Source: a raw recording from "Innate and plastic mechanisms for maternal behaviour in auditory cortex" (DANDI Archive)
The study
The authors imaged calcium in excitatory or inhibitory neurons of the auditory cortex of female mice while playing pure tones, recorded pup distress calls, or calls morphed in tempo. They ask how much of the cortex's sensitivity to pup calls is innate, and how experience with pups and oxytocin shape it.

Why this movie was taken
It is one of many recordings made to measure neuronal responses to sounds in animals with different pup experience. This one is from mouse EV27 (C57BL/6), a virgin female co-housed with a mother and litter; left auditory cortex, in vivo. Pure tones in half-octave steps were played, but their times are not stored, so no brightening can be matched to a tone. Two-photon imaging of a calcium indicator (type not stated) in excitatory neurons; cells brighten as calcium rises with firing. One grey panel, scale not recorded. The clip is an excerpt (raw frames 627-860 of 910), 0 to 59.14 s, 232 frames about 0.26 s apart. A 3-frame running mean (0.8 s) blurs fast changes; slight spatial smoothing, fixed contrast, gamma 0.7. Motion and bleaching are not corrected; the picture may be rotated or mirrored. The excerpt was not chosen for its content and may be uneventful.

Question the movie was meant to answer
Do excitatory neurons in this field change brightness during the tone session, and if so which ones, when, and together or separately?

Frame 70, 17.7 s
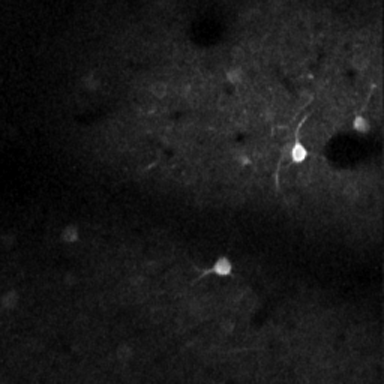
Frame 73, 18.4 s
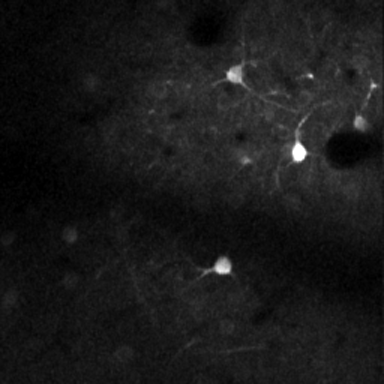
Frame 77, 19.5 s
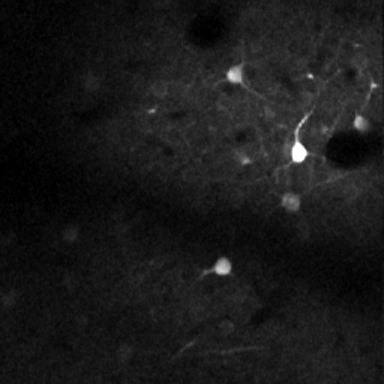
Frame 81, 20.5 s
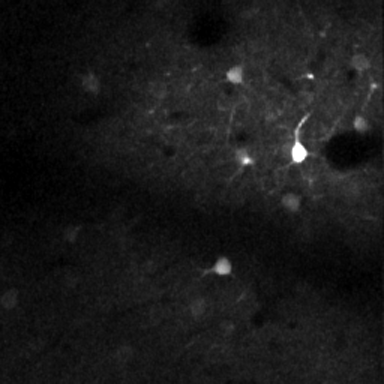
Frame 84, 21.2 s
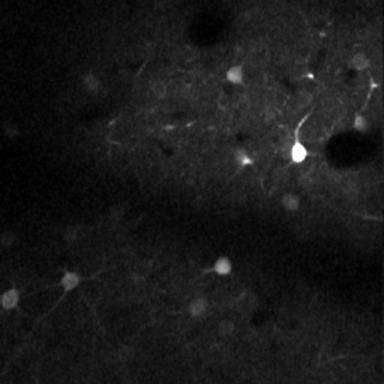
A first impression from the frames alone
Two widely spaced epochs recruit much the same set of neurons over several seconds. Seen: at about 17.7-21.5 s the brightest neuron, upper-vessel cell, soma below the brightest neuron, compact source, faint upper-right soma and lower-left pair become active over about four seconds. At about 50-57.3 s nearly the same set appears again: left-edge cell, brightest neuron and soma below it (52.2 s), upper-right soma, compact source with upper-vessel cell (55.3-55.6 s), then the lower-left partner. The order is only partly preserved, and the lower bright cell joins the first epoch more clearly than the second. Established: cortical networks can reactivate overlapping ensembles. Inference: a repeated stimulus, a recurring internal state or chance could all give this.

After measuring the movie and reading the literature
Possible repeat of a neuron group, not established
Six of seven named auditory-cortex neurons that brightened around 18-21 s brightened again between 49 and 58 s, but in a different order, and tests on one minute of film cannot settle whether this beats chance.

What cannot be tested comes first. Sound times are not stored and only 234 of 910 raw frames are shown, so cause is open and there is a single candidate pair of epochs.

What is seen: excitatory neurons in the auditory cortex of one pup-experienced virgin mouse switch on one after another between 17.7 and 21 s. Whole cell bodies and dendrites brighten, in a field that moves by less than one pixel. Six of seven named cells have onsets again between 48.6 and 57.6 s. Over 22 somata, 9 are active in both epochs. The exception is the brightest neuron, which re-ignites earlier, at 43.8 and 46.3 s, and is display-clipped in much of both epochs. The second epoch is twice as long and no busier than chance (12 of 22 against 11.1), and the order is unrelated (tau 0.00).

Is the shared membership more than chance? The results conflict. For hand-placed somata, the best match to the first epoch anywhere else is 8 of 13 against 7.3 expected (p=0.38); eight settings give p from 0.054 to 0.66. The named seven reach p=0.159 once all windows are searched, and cell pairs that fire together in one half do not do so in the other (p=0.49).

Against this, a segmentation not guided by the reader selects the same two intervals, sharing 10 of 39 regions against 6.4 expected, in none of 600 shuffles. I first blamed dendrites counted as separate cells, but merging correlated regions does not remove the excess. It is nevertheless fragile: 9 of 36 related analyses reach p<0.05, and only 1 of 12 with correlated regions removed does so at this pair. Automatic somata alone give p=0.10. The hand-picked windows give p=0.001-0.010, but they were chosen after viewing. One loose all-pairs search gives p=0.037.

The soma test reliably finds planted repeats of 11 of 13 cells, but only 9 times in 40 for 7 of 13. A partial repeat could therefore be missed.

A shared lag near 36 s, which a repeated stimulus might give, appears in one segmentation (p=0.025) and not in the others or in hand somata. Mild clustering in epoch 1 and in three other movies would fit a network state. None of the five other movies shows excess sharing.

The nearest opened paper, PMC9534770, describes sub-second assemblies in auditory cortex with known sounds. The source paper could not be opened; its record does not mention repeats.

Conclusion: real activity with overlapping membership and no preserved order; chance is the leading explanation at about 65%, but a weak recurrence is not excluded.

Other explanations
1. Recurring network or arousal state (about 15%). For: epoch 1 is denser than chance (hand somata, maximum-window p=0.020-0.055), and onset clustering occurs in 3 of 5 other movies. Against: epoch 2 is not denser (p=0.42).
2. A repeated tone or tone sequence (about 15%). For: a lag near 36.1 s joins 7 of 39 automatic ROIs (p=0.025); automatic ROIs show an 11-frame rhythm (p=0.026). Against: the lag effect vanishes after removing correlated ROIs (p=0.32), in other segmentations (p=0.18-0.40), and in hand somata (best lag 9.2 s, p=0.50); hand somata show no rhythm (p=0.24). Without sound times it is untested.
3. A stored, ordered sequence (about 4%). Against: tau near 0 and no stable pair coactivity; weak power.
4. Motion or focus artefact (under 1%): sub-pixel shifts, cell-shaped rises.

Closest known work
Nearest: PMC9534770 (passages opened). Mouse auditory cortex, two-photon at 30 Hz, up to 1,200 cells; population events of about 0.3-0.4 s, with ongoing and evoked assemblies compared by similarity and shuffles. Same: recurring cell groups in auditory cortex. Differs: sub-second events and known sound times; here onsets spread over 4-9 s. What would be left as new is only a multi-second, order-free recurrence, which is not established.
PMC6737089 (passages opened): spontaneous and tone-evoked A1 ensembles, shuffle controls; different statistic and timescale.
PMC12685297 (passages opened): states that repeats of one tone recruit different subsets; does not test slow repeats.
PMC8376248 (passages opened): visual-cortex ensembles kept for weeks above shuffled controls; other area, far more data.
PMC8387235 (passages opened): related co-housing and oxytocin study; no such analysis in the passages read.
PMC4697675 (abstract only): model of discrete auditory response states.

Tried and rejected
- Drift, focus and duplicated frames as the cause: rejected.
- Could processing have made it? There is no projection. The 3-frame mean blurs onsets by about a frame or two and is shared by data and shuffles, so it cannot create overlap 30 s apart. Clipping hides the brightest cell's later events. The excerpt (234 of 910 raw frames) leaves one candidate pair and makes chance pairing easy (inference).
- Preserved order: not found. Tone clock: a 20-frame field-level peak is absent in hand-somata onsets.
- My earlier attribution of the automatic-ROI excess to duplicated dendrites: withdrawn as a full explanation after merging failed to remove it.
- My earlier "not real": withdrawn, since power for partial repeats is low and automatic ROIs pick the same pair.
- Limits: 22 hand-placed somata, 87 onsets; c77, c84, c24 and c67 are faint.

